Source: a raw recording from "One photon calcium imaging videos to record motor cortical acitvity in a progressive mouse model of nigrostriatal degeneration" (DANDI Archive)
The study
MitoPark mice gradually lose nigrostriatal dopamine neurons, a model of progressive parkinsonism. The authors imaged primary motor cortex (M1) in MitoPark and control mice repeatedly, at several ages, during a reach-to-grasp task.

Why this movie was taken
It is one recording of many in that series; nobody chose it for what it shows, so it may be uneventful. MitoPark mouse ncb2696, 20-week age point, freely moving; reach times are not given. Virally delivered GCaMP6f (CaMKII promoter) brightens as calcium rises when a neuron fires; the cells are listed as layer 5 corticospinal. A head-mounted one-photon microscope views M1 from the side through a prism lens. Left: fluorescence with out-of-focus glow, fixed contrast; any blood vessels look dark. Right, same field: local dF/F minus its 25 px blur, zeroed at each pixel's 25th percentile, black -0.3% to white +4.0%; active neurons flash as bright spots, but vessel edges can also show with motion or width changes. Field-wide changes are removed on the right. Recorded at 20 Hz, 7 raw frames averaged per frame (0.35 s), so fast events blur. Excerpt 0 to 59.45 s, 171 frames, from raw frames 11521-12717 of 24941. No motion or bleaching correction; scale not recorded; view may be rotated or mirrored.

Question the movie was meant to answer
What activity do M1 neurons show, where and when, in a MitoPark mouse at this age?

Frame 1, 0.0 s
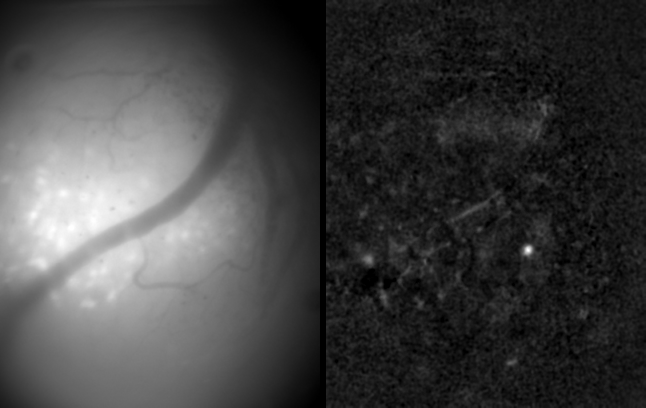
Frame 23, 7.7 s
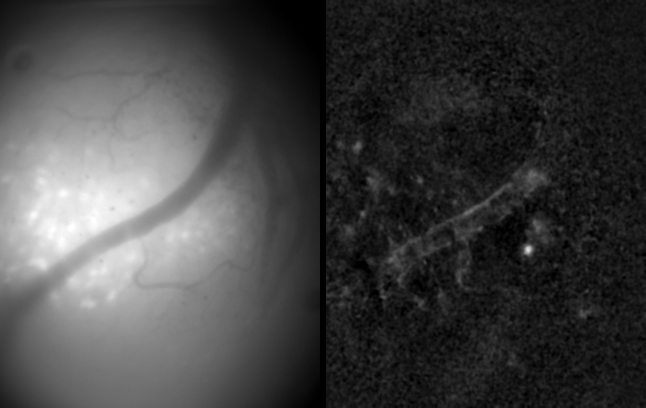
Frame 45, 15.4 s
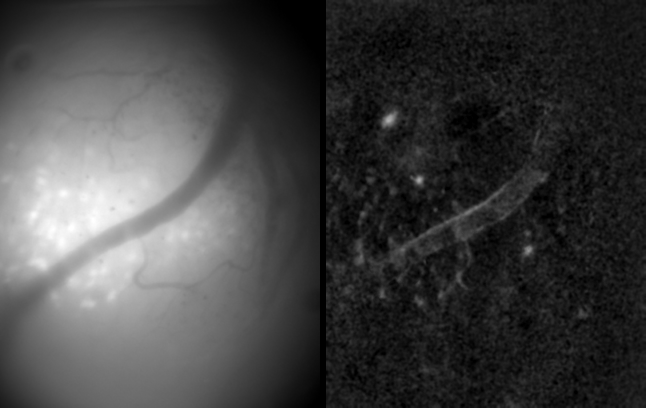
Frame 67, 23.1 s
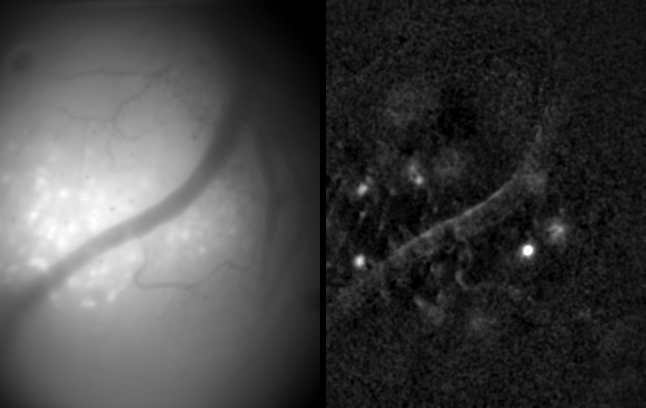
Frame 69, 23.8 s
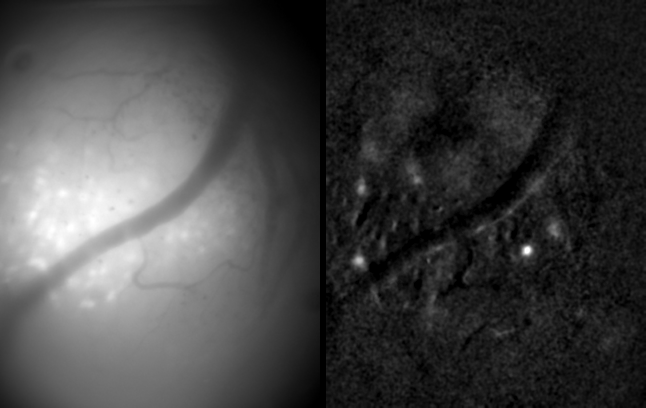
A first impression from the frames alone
Two adjacent corticospinal neurons swap dominance across the tissue-shift and dilation episode. Seen: one neuron is the recurrent source up to about 24 s, then almost silent from about 28 to 44 s. Its close neighbour, inconspicuous before the shift, is the most persistent source from about 33 s to the end. From 46 s both can be active, sometimes together (46.5, 56.0 s), sometimes not. The notes report that both keep their rises after movement correction. Inference: adjacent layer 5 cells may receive separately gated drive, and a movement or arousal change may have switched which one is driven. Main alternative: an axial focus change at 23.8 s, which in-plane correction cannot remove.

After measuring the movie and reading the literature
One neuron quiets as its neighbour starts firing
In one minute of recording from one parkinsonian mouse, a motor cortex neuron went quiet at about the time a close neighbour became active, around a small tissue shift; focus change does not explain it, but it happened only once and its cause is untested.

Whether a movement or arousal change caused this cannot be tested here: no behaviour came with the clip, and the change occurs once, in 1 pair of cells in 1 minute of a 20-minute session.

What is seen: two cells 23 px apart in a MitoPark mouse's motor cortex. A fires in bouts until 23 s, falls to its resting brightness, and resumes at about 46 s. B, bright but unchanging at first, begins to rise at 24.85 s and stays elevated. Between A's peak and B's rise the field slips sideways by about half a pixel, growing to 0.8 px, and the large vessel changes.

Optics are an unlikely cause. Of 46 other static sites in the patch, 33 to 36 keep their contrast within 0.3 points, the median change is about zero, and B gains up to 3.7. Blur and simulated shift cannot brighten B. A few sites do change by up to 0.9 points and sharpness rises 1-3%, so a very small focus change is not excluded. The display matters: its percentile zero hides B's bright baseline, its ceiling clips both cells, and the uncorrected shift exaggerates B's first seconds. Averaging seven frames blurs timing to 0.35 s but cannot make changes lasting tens of seconds. The one-minute excerpt could make occasional bouts look like a switch.

"Swap" claims too much. A had paused at 10-17 s with B silent, and when A resumed B stayed active. Overall correlation is within chance (r = -0.22, p = 0.34) and within epochs the cells tend to rise together.

Evidence on a common cause is mixed. In this movie near pairs change oppositely no more than expected (20 of 50, permuted 40%), but 3 of 5 other movies show a small excess, in MitoPark and control mice alike. A/B is stronger than any of 1293 near pairs elsewhere, its family-wise chance probability is 0.025, and activity turnover at the shift is modestly high (p = 0.035). Both tests use a split time chosen after seeing the movie. I therefore put separate bouts at about 0.55 and a shared state change at about 0.38.

The nearest idea in print is salt-and-pepper mixing of differently responding cells in layer 2/3 (PMC13331482). The likely source preprint, PMC13252005, reports heterogeneous corticospinal responses but, in its text, no neighbour handover. What is new is one unaveraged instance. Corticospinal identity is also unverified, since the red channel is absent. The full recording aligned to reaches would decide.

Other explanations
1. A shared behavioural-state change driving the two cells in opposite directions (the first reader's inference): about 0.38. For: family-wise p 0.025 and turnover p 0.035 above; 7 of 39 shift-independent sites go down and 12 up. Against: one event, no behaviour record; the turnover measure also peaks near mid-clip in the 16-week movie (24.8 s); A did not depend on B before or after.
2. Focus change at 23.8 s: about 0.04. Of 46 other static sites in the patch, 33, 35 and 36 stay within 0.3 points of their earlier contrast in frames 81-95, 96-126 and 132-171 (44, 41, 40 within 0.5). The median change is about 0 and the common gain factor over 21 bright sites 0.985, 1.002, 0.992; B gains 1.3 to 3.7. Added blur dims all cells and leaves A's event contrast at 5.25 even at 2 px. A's event width is 3.12 and 3.07 px early, 3.31 late. Against this rejection: some sites change by up to -0.87 or +0.75, A's late width is slightly larger, and sharpness measures rise 1-3%, so a very small focus change is not excluded.
3. In-plane shift artefact as whole cause: about 0.02. A simulated shift lowers B (9.69 to 9.31) and barely changes A (3.54 to 3.43). It does inflate B just after the shift (8.9 raw, 7.9 corrected), and 13 of 52 field sites follow the shift trace.
4. Crosstalk or lateral inhibition: about 0.01. A's peak precedes B's rise, both are later active together, and far-side surrounds give the same result.

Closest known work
PMC13331482 (opened, passages) is nearest for the idea: in layer 2/3 of healthy head-fixed mice, differently responding reach-to-grasp subpopulations are salt-and-pepper intermingled. It differs in layer, in disease state and in using trial averages.
PMC13252005 (opened) is nearest for the preparation: CSp cells are heterogeneous, about 50% non-modulated in controls and the rest up or down.
What is left as new: only a single, unaveraged instance of a near pair changing in opposite directions for tens of seconds.
PMC10175564 (opened, passages): corticospinal temporal coding in training; no neighbour analysis in the passages read.
PMC9732016 and PMC7318612: abstracts only.

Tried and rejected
First registration call failed on a library argument and was redone by least squares. Mean absolute residual on unfiltered images rose after correction (1.13 to 1.39) because brightness changes dominate; the high-pass residual settled the sign. Anticorrelation: none beyond chance. My first draft called neighbour preference absent; the permutation test shows a small excess in 3 of 5 other movies, so that claim was dropped. My first draft also gave only an uncorrected pair p of 0.026; the family-wise test among shift-independent near pairs gives 0.025, so independence was lowered. Circular shifts assume roughly stationary traces, which these are not. The swap score divides by each cell's own range, so tonically active cells score higher and comparison across movies is rough. Synthetic blur and shift do not reproduce the change.

